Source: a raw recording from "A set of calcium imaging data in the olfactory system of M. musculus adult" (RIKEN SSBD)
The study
In vivo two-photon GCaMP imaging of the adult mouse olfactory system (sensory neurons, their axon terminals in glomeruli, and mitral/tufted cells). The collection compares activity during different nasal airflows and during odors at several dilutions.

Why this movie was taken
It is one recording of many, from a benzaldehyde 1:10000 series with periodic or continuous airflow; this is the periodic one, with one artificial sniff per 0.6 s (about 5.7 frames). Mitral/tufted dendrites in glomeruli, odor, dilution and airflow are inferred, not documented; the GCaMP variant is not recorded. Both panels show the same 509 x 24 µm strip, 0.66 µm per pixel. Top: gray fluorescence, lightly smoothed. Bottom: dF/F against the 41-46 s mean, 4 µm blur: black no change, red +30%, yellow +80%, white +150% or more, blue -25%, cyan -50%. 188 frames, 0.106 s apart, each the mean of 3 scans, cover 41.0-60.8 s of a 315 s recording. Odor onset, first of six presentations, is estimated at about 48 s from signals in sampled trials; no stimulus or breathing trace exists. Motion, bleaching and detector offset are uncorrected.

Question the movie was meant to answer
Does fluorescence in the strip change over time, with the sniff cycle or around the estimated odor time, and if so where and in which direction?

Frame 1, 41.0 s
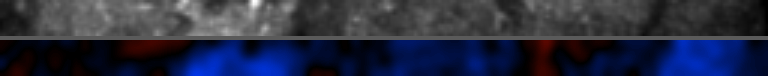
The strip probably crosses several glomeruli of the olfactory bulb, where sensory axons expressing the same odorant receptor converge and release glutamate onto the apical dendrites of mitral and tufted cells. If GCaMP is in those dendrites, as inferred, its fluorescence follows the calcium that enters during synaptic drive and spiking, while periglomerular interneurons curb that drive. In other work, airflow alone can also excite mechanosensitive sensory neurons, so dendrites may follow each sniff even without odor. The experiment asks how rhythmic airflow, one artificial sniff per 0.6 s, shapes activity before and during benzaldehyde.

The estimated odor onset is still about 7 s away, so this should be a resting state. The labelled neuropil forms patches tens of micrometres wide separated by darker gaps, as expected for glomeruli with their surrounding cells and vessels. Calcium signal is not uniform: the brightest patch and one near the dim end average about 13–15% below their own 41–46 s mean (down to 20% in the lowest parts), a patch between them is about 7% below, and a narrow zone is slightly above. Glomerulus-sized dips suggest these dendrites fluctuate at baseline, perhaps caught between sniff-driven calcium rises. One frame cannot separate that from slow drift, noise or tissue motion.

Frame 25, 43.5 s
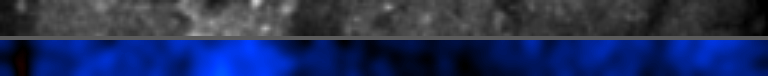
The glomeruli are being driven rhythmically before odor, most likely by each artificial sniff. Their calcium rises and falls on a steady 0.6 s cycle that repeats four times in this stretch. The brightest glomerulus swings between roughly 20–27% below and 22–37% above the 41–46 s mean, the patch near the dim end by about 20% either way, and the others less. The present dip is therefore a trough between sniffs, which argues against the slow drift left open earlier.

Glomeruli also differ in timing. At 41.8 s the dim-end patch is strongly up while its neighbour sits slightly below its mean; by 41.4 s phase, later in the cycle, the dim-end patch is only weakly raised while the brightest stays high. Mechanosensitive input, receptor-specific latency and local inhibition could set these differences. Patch outlines hold their place to within a fraction of a micrometre, so sideways motion is not the cause, but focus shifts tied to airflow could still add to the swings.

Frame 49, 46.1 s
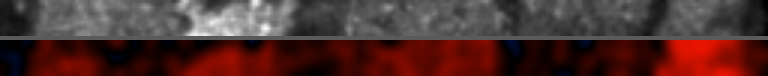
The glomeruli keep following the rhythm before odor, in a repeatable order. At 43.5 s all dendrites are low. Calcium then rises first in the brightest glomerulus and the dim-end one, while the brightest one's neighbour is still below its mean (44.8 s). All are then raised together (46.1 and 44.4 s). The two leaders fall first, with the brightest just below its mean while most others remain raised (45.7 s), and they reach the deepest trough (45.2 s). Over the cycles the neighbour lags the brightest by only about 0.06 s, roughly half the interval between frames; the dim-end glomerulus is about 0.02 s ahead.

Larger swings in the early glomeruli suggest stronger airflow-driven input that recruits dendrites sooner, perhaps followed by faster periglomerular inhibition. This strengthens the earlier case for timing differences, since a uniform brightness change would move every glomerulus together. Local focus shifts could still contribute to the size of the swings.

The dim-end rise of roughly 25% at 46.1 s fits a sniff peak and is no evidence of odor yet.

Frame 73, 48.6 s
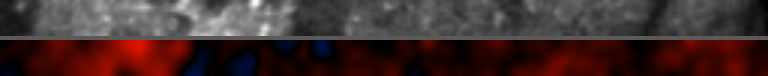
The glomeruli keep cycling with the sniffs, and no dendrites show a sustained rise yet, although the estimated odor onset has just passed. About one artificial sniff later, that could mean the odor has not arrived, that its input is weak, or that the onset estimate is off.

The lead–lag order holds. In the rising phase (47.8 s) calcium in the brightest and dim-end glomeruli is already back at the mean while the brightest one's neighbour is still about 14% below it. The brightest and dim-end glomeruli peak at 22–25% at 47.4 s, then drop into troughs (46.5 and 48.2 s), the brightest to about 30% below its mean, while at 48.2 s the neighbour has barely dipped.

The present frame probably falls just after the peak: the brightest is back at its mean while its neighbour is still up roughly 14%. This opposition argues against a whole-field brightness change. The neighbour's rise is within the range of its earlier sniff peaks (about 7–21%), so its later timing explains it and nothing points to odor.

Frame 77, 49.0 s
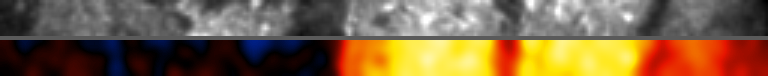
Odor has probably just reached the nose, and it drives a selected set of glomeruli. After a shared trough at about 48.8 s, dendrites in the two glomeruli between the brightest one and the dim-end one rise first. Their calcium goes from below the mean to about 30% above it in one 0.1 s step, then to roughly 90–105% at 49.0 s, far above any sniff peak so far. The dim-end glomerulus joins more weakly: it reaches about 37%, against 20–25% at its usual sniff peak, so only part of its rise need be odor.

The brightest glomerulus was still in its trough when this rise began and has only climbed back to its mean, as at this phase of an earlier sniff; its neighbour is also near its mean. That contrast, with outlines in place, argues against motion or a whole-field change. Probably benzaldehyde, carried in by one artificial sniff, activates the receptors feeding these glomeruli, and their axons release glutamate strongly enough to reverse the usual firing order.

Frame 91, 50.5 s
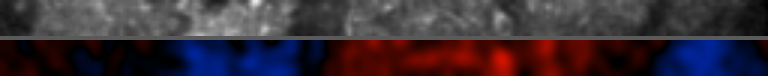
The odor-driven dendrites fire in two waves about 0.6 s apart, then lose their calcium signal quickly, while the brightest and dim-end glomeruli keep the airflow rhythm. The two glomeruli between these reach about 105–110% at 49.2 s and fall together by 49.5 s, the one nearer the brightest to about 60% and its partner to 36%. Both climb again to 90–105% at 49.7–49.8 s. Fresh odor on the next sniff could renew the input, but these glomeruli also rise twice under continuous airflow, so pulsed odor delivery may suffice. Both are near 45% by 50.0 s; the one nearer the brightest holds that level until 50.2 s while its partner drops to 20% or less, and only about 10% is left at 50.5 s. Odor leaving the nose, receptor adaptation or presynaptic inhibition could end the drive; indicator kinetics may prolong the tail.

The brightest one's neighbour is held down meanwhile. Its sniff peaks shrink to about +2, −2 and +4%, against 7–21% before, while the brightest and dim-end glomeruli still reach 13–24%. Lateral inhibition or reduced axonal drive could explain this; imaging of glutamate on mitral/tufted dendrites elsewhere mostly favoured reduced drive for suppressive responses (PMC8059884). The dim-end glomerulus's odor response was brief, already mostly gone by 49.3 s.

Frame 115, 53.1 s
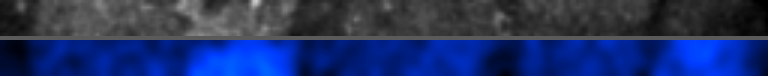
The odor response ends here, and the dendrites it recruited rejoin the airflow rhythm. Of the two glomeruli between the brightest and dim-end ones, the one nearer the brightest keeps an elevation of about 10–15% at 50.9–51.0 s, while its partner has already been about 9% below its mean at 50.7 s. Both are about 10% below at the 51.8 s trough. After that they swing only modestly with the rest, so odor drive and any calcium tail have probably gone. The brightest one's neighbour, held down during odor, reaches its usual sniff peak again, about 15% at 51.0 s.

The pre-odor order returns. The brightest and dim-end glomeruli fall first (50.5 and 51.8 s), while the brightest one's neighbour stays near its mean; then all are low (53.1 s). The leaders recover first (51.4 and 52.6 s), before a shared rise (51.0 s), and the neighbour is still raised as the brightest returns to its mean (52.2 s). Unchanged timing suggests airflow-driven input and local inhibition survived the odor. The present dip, about 22–25% in the leaders, fits an ordinary trough and gives no sign of odor-evoked suppression.

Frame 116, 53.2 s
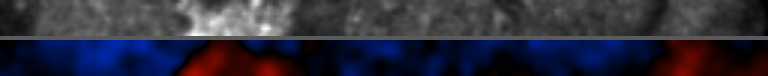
The next sniff's input reaches the leading glomeruli first, and here the lead shows within consecutive frames. Within about 0.1 s, dendrites in the brightest glomerulus climb from roughly 25% below their mean to about 6% above, and the dim-end ones rise as much. The brightest one's neighbour stays about 9% below its mean, barely out of its trough. The two odor-responsive glomeruli recover part of the way, to 4–6% below, so they follow the airflow again, having led only when odor arrived.

Such a steep rise suggests a synchronous burst of glutamate from airflow-activated axons, probably with dendritic spiking. Part of the brightest glomerulus remains slightly below its mean; different dendrites there may be recruited unequally, or a small focus shift may contribute. A bright spot inside it brightens in place, which argues against sideways motion as the main cause.

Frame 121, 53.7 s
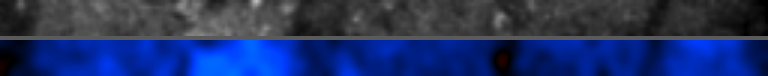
Dendrites across the strip complete one whole sniff cycle, and the lead shows frame by frame. The brightest and dim-end glomeruli peak first, about 22–23% above their means at 53.3 s. The brightest one's neighbour peaks one frame (0.1 s) later at roughly 14%, and stays slightly raised at 53.5 s, when the leaders are already below their means. By 53.7 s all are low, the brightest by about 27%, roughly 0.6 s after the 53.1 s trough.

Fluorescence in the brightest glomerulus falls by about 40% in 0.4 s. Such a fall probably needs input to stop abruptly, perhaps with periglomerular inhibition, while calcium is cleared quickly. The odor-recruited dendrites swing only from roughly 5% above to 12% below, so they show no renewed odor drive.

A small bright structure near those dendrites stays at about its mean during the trough, which argues against uniform dimming. The pattern within the brightest glomerulus also differs between trough and peak, so some dendrites probably swing more than others, though a focus shift may contribute.

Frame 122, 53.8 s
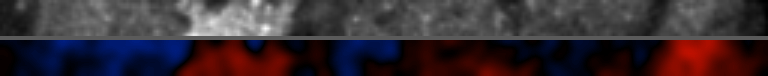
The next sniff recruits the leading glomeruli again, about 0.6 s after the previous upstroke, so the lead now repeats on two successive cycles. In one 0.1 s step, calcium signal in the brightest glomerulus climbs from about 27% below its mean to roughly 10% above, and the dim-end one reaches about 16–19% above. The brightest one's neighbour is still about 6% below. Airflow-activated axons probably release glutamate in near-synchrony onto the leaders, and less strongly or later onto the neighbour.

The odor-recruited dendrites follow unevenly: part of the glomerulus nearer the brightest lags below its mean while the rest is slightly raised, and its partner is near its mean. None shows renewed odor drive.

A small part of the brightest glomerulus again stays just below its mean, perhaps dendrites recruited less strongly. The small structure that stood out in the trough rises only about 6%, so it probably follows the airflow weakly, though some of that signal may spread from the glomeruli beside it.

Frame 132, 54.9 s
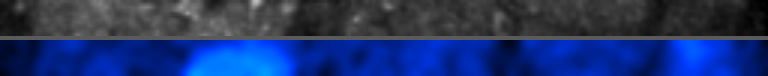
Airflow drives the glomeruli through nearly two more sniff cycles, with troughs about 0.6 s apart (53.7, 54.2 and 54.9 s), and the neighbour's lag is again visible. Its dendrites reach about 21% above their mean at 54.0 s, when the brightest glomerulus is already near its own mean. They remain about 10% up at 54.1 s while the leaders sit 11–17% below. This opposition recurs more mildly at 54.7 s, probably because the leaders' input ends earlier or local inhibition cuts it sooner.

The two leaders are not identical: at 54.3 s the dim-end dendrites have nearly recovered, to about 4% below their mean, while the brightest remains about 18% down, perhaps because glutamate drive arrives earlier or inhibition is weaker.

By 54.9 s calcium signal is low everywhere, about 31% below the mean in the brightest, close to earlier deep troughs. The gaps dim too, so out-of-focus neuropil signal or a focus shift may contribute. The odor-recruited dendrites follow modestly, with no renewed odor drive.

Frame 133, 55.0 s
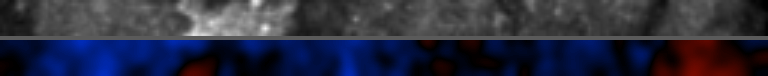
The next sniff restarts airflow-driven input, and the two leading glomeruli respond first, though not equally. In one 0.1 s step the dim-end dendrites go from about 22% below their mean to roughly 8% above, while those in the brightest glomerulus climb from about 31% below only to near their mean. This extends the 54.3 s hint that the dim-end glomerulus recovers sooner; its glutamate drive may arrive earlier, or the brightest may simply start from a deeper trough.

The brightest one's neighbour does not join: its dendrites stay roughly 11% below their mean, almost unchanged. Rise beside no recovery argues against a uniform brightness change. Within the brightest glomerulus the margin facing this neighbour is slightly raised while the rest is not, and that side also tends to lead in other cycles, so its dendrites may be recruited first.

The odor-recruited dendrites climb most of the way back, to about 4–5% below their mean, with small patches just above it, so there is still no renewed odor drive.

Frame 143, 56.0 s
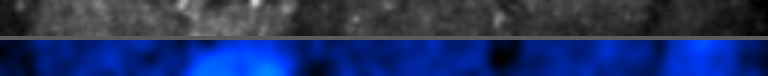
The glomeruli pass through nearly two more airflow cycles, with shared troughs near 55.5 and 56.0 s and no renewed odor response. The dim-end dendrites' lead does not extend to the fall: at 55.3 s they are about 6% below their mean and those in the brightest glomerulus about 4% below, hardly apart, while the neighbour's are slightly raised. A lead on the rise alone fits earlier onset of glutamate drive, or a quicker climb because the brightest starts from a deeper trough; it does not favour one over the other.

Both sniffs drive the leaders to a similar level, about 23% at 55.1 s and 24–26% at 55.7 s, against about 10% in the neighbour and 7–8% in the odor-recruited dendrites. Synchronous axonal input is therefore fairly steady from sniff to sniff.

By 56.0 s the brightest is about 26% down. The small structure between the odor-recruited glomeruli stays near its mean, as at 53.7 s; it follows airflow only weakly, or may shift into focus with each cycle.

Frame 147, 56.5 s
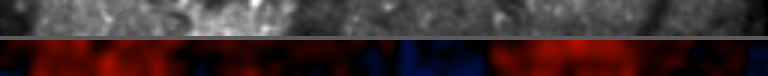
One more sniff drives the glomeruli, and the two odor-recruited ones now part ways. The dim-end dendrites lead again: at 56.1 s they are only about 5% below their mean while those in the brightest are still about 16% down, and at 56.2 s they peak near 25% against roughly 15%. This supports earlier or stronger glutamate drive to the dim-end glomerulus. Both leaders are back near their means at 56.5 s, while the brightest one's neighbour stays about 11% up, the familiar lag.

The odor-recruited glomerulus nearer the dim end lags too. Part of it is still below its mean at 56.2 s, yet it reaches about 13% at 56.5 s, when its partner has slipped to just below its mean. The pair probably shares odor sensitivity but not airflow timing, perhaps through different receptors or local inhibition. The rise is far below the odor response and is no sign of odor.

The small structure between them rises about 10% here, so it does follow the airflow to some degree, though focus could contribute.

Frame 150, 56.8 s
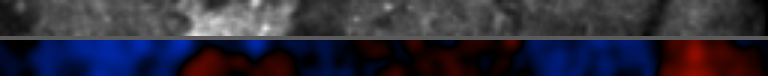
The next sniff splits the strip into early and late glomeruli, and the odor-recruited pair is split between the two groups. As the previous drive fades, calcium in the two leaders falls first: by 56.6 s both are about 13–17% below their means, while the partner nearer the dim end is still slightly raised. The leaders bottom out at 56.7 s, the brightest about 28% down. One 0.1 s step later the dim-end dendrites are about 10% up and the brightest has reached its mean, with most of it slightly above and its upper part still below.

The odor-recruited glomerulus nearer the brightest recovers with them, from about 14% below to its mean. Its partner does not recover and stays about 8% below, like the brightest one's neighbour at roughly 11%. This supports the 56.5 s idea that shared odor sensitivity need not mean shared airflow timing, probably because each glomerulus has its own receptor input and local inhibition. Strong recovery beside none in one step also argues against uniform dimming. No renewed odor drive appears.

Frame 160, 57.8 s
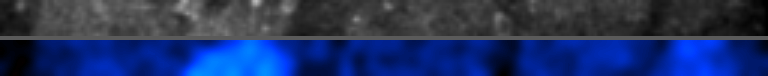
The airflow rhythm runs through nearly two more cycles, with troughs near 57.3 and 57.8 s, and the split within the odor-recruited pair now shows on the fall as well as the rise. The two leading glomeruli peak at about 26% at 56.9 s, and by 57.1 s their dendrites are about 5–9% below their means; the odor-recruited glomerulus nearer the brightest falls with them. Its partner and the brightest one's neighbour are still about 3–6% up. Early on both phases suggests that this glomerulus has its own input timing, though at 57.6 s the pair is not clearly split.

The second sniff drives the leaders to a similar level, about 19–22% at 57.5 s. The brightest then falls from slightly raised to about 30% below its mean within 0.2 s, fast for many GCaMP variants, so a focus shift may add to input ending and calcium clearance. The small structure between the odor-recruited glomeruli again stays within about 5% of its mean in both troughs. No odor drive returns.

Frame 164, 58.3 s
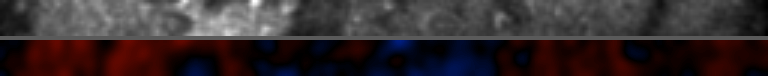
Airflow drives one more sniff through the glomeruli, and the odor-recruited pair now splits on both the rise and the fall of a single cycle. The dim-end dendrites start first: at 57.9 s they are nearly back to their mean while those in the brightest are still about 15% below. They peak at roughly 26% by 58.0 s, against 17% in the brightest, which holds near that level at 58.2 s.

The odor-recruited glomerulus nearer the brightest rises with these leaders, to about 6%, then slips slightly below its mean by 58.3 s. Its partner is still just below at 58.0 s but about 4% up at 58.3 s, as the brightest one's neighbour also remains raised. The changes are small, but a simple focus shift would not readily produce this crossover, so different input latencies, perhaps shaped by local inhibition, are more likely. The unclear split at 57.6 s was probably variation between sniffs. No odor-sized response returns.

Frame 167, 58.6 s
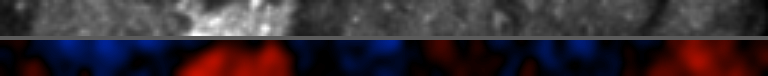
Another sniff ends and the next begins, and this time the two leading glomeruli restart together. Input ends early in the leaders: by 58.4 s dendrites in the brightest are about 19% below their mean and the dim-end ones 13% below. The odor-recruited glomerulus nearer the brightest falls with them, to about 11% below, while its partner and the brightest one's neighbour have dipped only 5–6%. All are low at 58.5 s, the brightest by about 27%.

One 0.1 s step later both leaders are roughly 12–14% up, so fluorescence in the brightest rises by about half, its bright spots staying in place. Such a jump suggests a synchronous glutamate burst, perhaps with dendritic spiking. The dim-end lead is not resolved here, probably because sampling caught the upstroke later. The neighbour still sits about 5% below.

The odor-recruited glomerulus nearer the brightest recovers unevenly, slightly raised only on the side facing its still-low partner, so its grouping with the leaders is clearer on the fall than on this rise. No odor-sized response returns.

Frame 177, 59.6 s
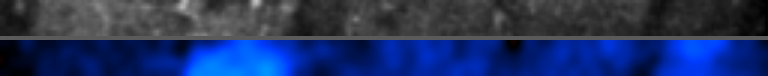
Airflow carries the glomeruli through about one and a half more sniff cycles, and the brightest glomerulus's neighbour lags on both. Its dendrites rise from below their mean to about 17% above at 58.8 s, when those in the brightest are already falling, and they stay slightly raised at 58.9 s while both leaders have dropped below their means. All are low by 59.1 s. The leaders return first, about 25% up at 59.3 s; the neighbour is strongest, about 16%, at 59.4 s. At 59.6 s it is only about 8% down, against about 30% in the brightest. The repeated delay fits later axonal input or slower local inhibition, and argues against uniform dimming.

The odor-recruited glomerulus nearer the dim end does not clearly share that delay now. It barely rises at 59.3–59.4 s, then is about 14% down, like its partner, at 59.6 s. Its late timing therefore probably varies between sniffs. No odor-sized response returns.

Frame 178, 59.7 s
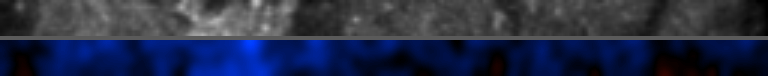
Another sniff begins to drive the strip, and the dim-end glomerulus clearly leads. In one 0.1 s step its dendrites recover from roughly 21% below their mean to about their mean, slightly above it along one margin. Those in the brightest glomerulus climb from about 30% to 15% below, unevenly, with the side facing the odor-recruited glomeruli lowest. As at 56.1 and 57.9 s, this frame probably catches the upstroke early, which supports the idea that the lead was missed at 58.6 s because sampling fell later. Earlier axonal glutamate release onto the dim-end dendrites is the likeliest cause, though the brightest also starts from a deeper trough.

The brightest one's neighbour does not recover and stays about 9% below, consistent with its later input. The odor-recruited pair recovers more than half of its dip, from 14% to about 5–6% below, without a clear split, so its timing difference is not evident here. No odor-sized response returns.

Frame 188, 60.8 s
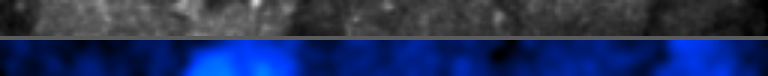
Airflow drives the glomeruli through nearly two more sniff cycles, and the split within the odor-recruited pair returns on the first. After a rise shared by all at 60.0 s, input ends early in the leaders. By 60.1 s dendrites in the brightest glomerulus are about 4% below their mean and the dim-end ones are near theirs. The odor-recruited glomerulus nearer the brightest falls with them, while its partner and the brightest one's neighbour stay 6–9% up. This bears out the view at 59.6 s that the size of the partner's delay varies between sniffs, since at 60.6 s the pair is not clearly split.

At 60.5 s the dim-end dendrites reach about 28%, against roughly 17% in the brightest, then fall sharply; the neighbour is strongest at 60.6 s and only about 7% down at 60.8 s, when the brightest is down 26%. Lasting differences in axonal input and local inhibition probably set this order. Since 51 s no odor-sized response has returned; only the sniff rhythm persists.

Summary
Olfactory glomeruli gather axons that, in other work, share one receptor type and release glutamate onto mitral/tufted dendrites, while periglomerular cells restrain that drive. If the GCaMP is in those dendrites, as inferred, its signal follows their calcium. Before odor (41.0–48.8 s), calcium rises and falls on a steady 0.60 s cycle, most in the brightest and dim-end glomeruli, while the brightest one's neighbour lags. Around 48.9–49.0 s, two middle glomeruli that follow airflow only weakly begin to rise, probably as benzaldehyde arrives. They peak at about 105–110% at 49.2 s, dip to about 60% and 36% at 49.5 s, rise again to 90–105% at 49.7–49.8 s, and are near 10% by 50.5 s. The dim-end glomerulus joins briefly (37% against its usual 20–25%), the brightest one shows no clear odor response, and its neighbour's sniff peaks nearly vanish until 51.0 s. From about 52 to 60.8 s only the rhythm remains: the leaders usually peak at about 15–28% and the brightest falls to 21–31% below its mean, with the same overall order as before odor.

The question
Largely answered for where and in which direction. With the inferred sniff cycle the signal moves both ways in every glomerulus, most in the brightest and dim-end ones. No such 0.6 s baseline rhythm appears in the same strip under continuous airflow, which ties it to the pulsed airflow. Around the estimated odor time it rises locally, in the two middle glomeruli and weakly at the dim end. A brief decrease accompanies this: the neighbour of the brightest glomerulus peaks at only +2, −2 and +4% for three sniffs, against 7–21% before. No lasting decrease is evident. The causes are less certain: there is no breathing or stimulus trace, only one presentation is seen, and focus shifts could add to strip-wide troughs. Sideways motion stays below about 0.4 µm, and staggered timing between glomeruli argues against uniform dimming alone.

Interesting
1. Each glomerulus keeps its own place in the sniff. The neighbour lags the brightest by about 0.06 s, the middle glomerulus nearer the dim end usually lags by about 0.045 s, and the other middle one moves with the brightest. The dim-end glomerulus leads by about 0.02 s, but on the rise only. Receptor-specific axonal input or local inhibition could set this order. I am sure of the neighbour's lag, fairly sure of the others, and unsure of the cause. Faster scanning with a breathing trace, axonal imaging and blocking GABA receptors would test it.

2. Airflow and odor favour different glomeruli: the middle pair swings weakly with sniffs yet leads at 49.0 s, while the neighbour is held down. Airflow sensitivity may be separate from benzaldehyde sensitivity, and the suppression could be lateral inhibition or reduced axonal drive. I am moderately sure, from one presentation. All six presentations, several dilutions and odor-free airflow controls would test it.

3. The odor response comes in two waves 0.6 s apart, then fades while airflow continues. Under continuous airflow the same glomeruli also show two rises and then fade, so the waves and the ending may come from the odor pulses, with no need for sniffing. Receptor adaptation or presynaptic inhibition could add. I am sure of the waves and the fading but not their cause. A photoionization detector trace, longer pulses and simultaneous imaging of axonal glutamate release would separate these.

